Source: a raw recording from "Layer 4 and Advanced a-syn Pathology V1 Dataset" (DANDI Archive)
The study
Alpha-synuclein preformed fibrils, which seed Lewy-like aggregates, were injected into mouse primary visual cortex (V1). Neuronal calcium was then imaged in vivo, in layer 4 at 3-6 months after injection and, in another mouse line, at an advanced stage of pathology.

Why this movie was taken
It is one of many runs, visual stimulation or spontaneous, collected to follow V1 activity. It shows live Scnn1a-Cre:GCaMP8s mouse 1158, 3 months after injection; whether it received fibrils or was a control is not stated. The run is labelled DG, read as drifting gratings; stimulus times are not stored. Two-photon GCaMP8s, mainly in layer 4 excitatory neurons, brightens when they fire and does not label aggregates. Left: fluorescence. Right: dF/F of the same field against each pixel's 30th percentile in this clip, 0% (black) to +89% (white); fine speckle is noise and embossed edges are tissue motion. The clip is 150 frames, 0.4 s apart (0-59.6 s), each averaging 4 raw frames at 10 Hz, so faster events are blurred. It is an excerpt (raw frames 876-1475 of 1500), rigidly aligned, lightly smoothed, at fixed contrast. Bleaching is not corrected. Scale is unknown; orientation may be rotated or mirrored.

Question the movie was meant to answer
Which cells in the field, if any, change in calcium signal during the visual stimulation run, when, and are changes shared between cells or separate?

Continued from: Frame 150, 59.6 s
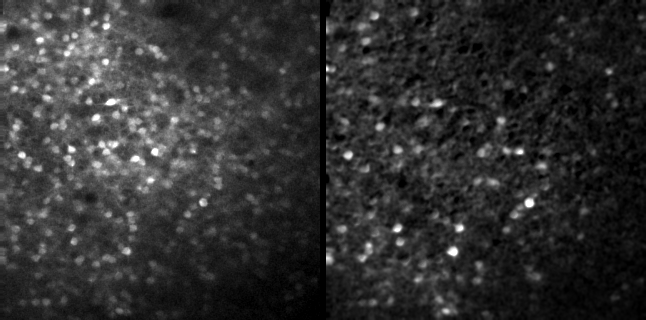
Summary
Layer 4 excitatory neurons in V1 normally pass visual thalamic drive to one another and to the upper layers. Spikes admit calcium, which brightens GCaMP8s until it is cleared.

Here the population alternated between field-wide rises and near-silent troughs, while small, changing sets of neurons followed their own schedules. The rises recurred about every 4 s: the field was brightest near 0, 4.0, 15.6, 28.0, 32.0, 39.6, 52.0 and 56.4 s, with weaker rises between and off-beat ones at 18.8, 34.4 and 46.8 s. Deep troughs came near 14.4, 26.4, 38.4, 42.8 and 50.0 s. From 52 to 57 s the field stayed raised without a deep trough and recruited the most cells.

Single cells stood apart. One soma burst alone at 9.6 s and again at 58-59.6 s; another stayed near the display ceiling from 19.2 to 22.8 s and fired again at 57.6 s; a left-edge pair flared at 30.8-31.2 s with lit processes. Others peaked at 34.4 s (central), 46.8 s (far right) and 59.2 s (lower field).

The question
Largely answered for this excerpt. Many neurons clearly changed, and their signals were both shared and separate. Separate activity is firm: one cell outlasted the shared bout at 19.2-22.8 s, one soma burst over quiet neuropil at 9.6 s and one at 37.6 s. The shared rises also look physiological. Practically every cell and neuropil patch rose together in proportion to its baseline, which display light leaking into the detector would not do, and the size of the rise followed neither sideways tissue shifts nor changes in the field's pattern. A global brightness change cannot be wholly excluded. The 4 s rhythm suggests that gratings, shown repeatedly, drove much of the shared signal, but stimulus times are not stored, so no response can be assigned to a particular grating. The movie cannot reveal any effect of fibrils.

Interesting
1. The field-wide signal carries a 4 s rhythm, about 30% of its variance after slow drift is removed. The same rhythm appears in another DG run of this mouse and in DG runs of two other mice; it is weak in a fourth mouse and absent from this mouse's spontaneous run. A 4 s stimulus cycle would explain this. Moderate to high confidence in stimulus locking, low in which part of the cycle is the grating. Test by aligning to stimulus times and to running and pupil records.

2. The neurons that stand out change faster than the shared rhythm repeats: the pattern of active cells resembles itself weakly 4 s later and not at all after 8 s. Successive gratings of different orientation or direction could recruit different tuned cells. Low to moderate confidence, because spontaneous turnover would look similar. Test by sorting responses by grating direction.

3. Processes seemed to dim before their somata at 31.6-32.4, 35.2 and 47.2 s. Faster calcium clearance from thin dendrites could explain this. Low confidence, because the brightest somata were at the display ceiling, which hides their early decline. Test with unsaturated volumetric imaging and a calcium-independent second fluorophore.

4. The lower-left zone was favoured at 23.6-24.0, 53.6-54.0 and 58.8-59.2 s. This could reflect retinotopic input or local recurrent activity. Low to moderate confidence. Test by mapping receptive fields and showing localized gratings.

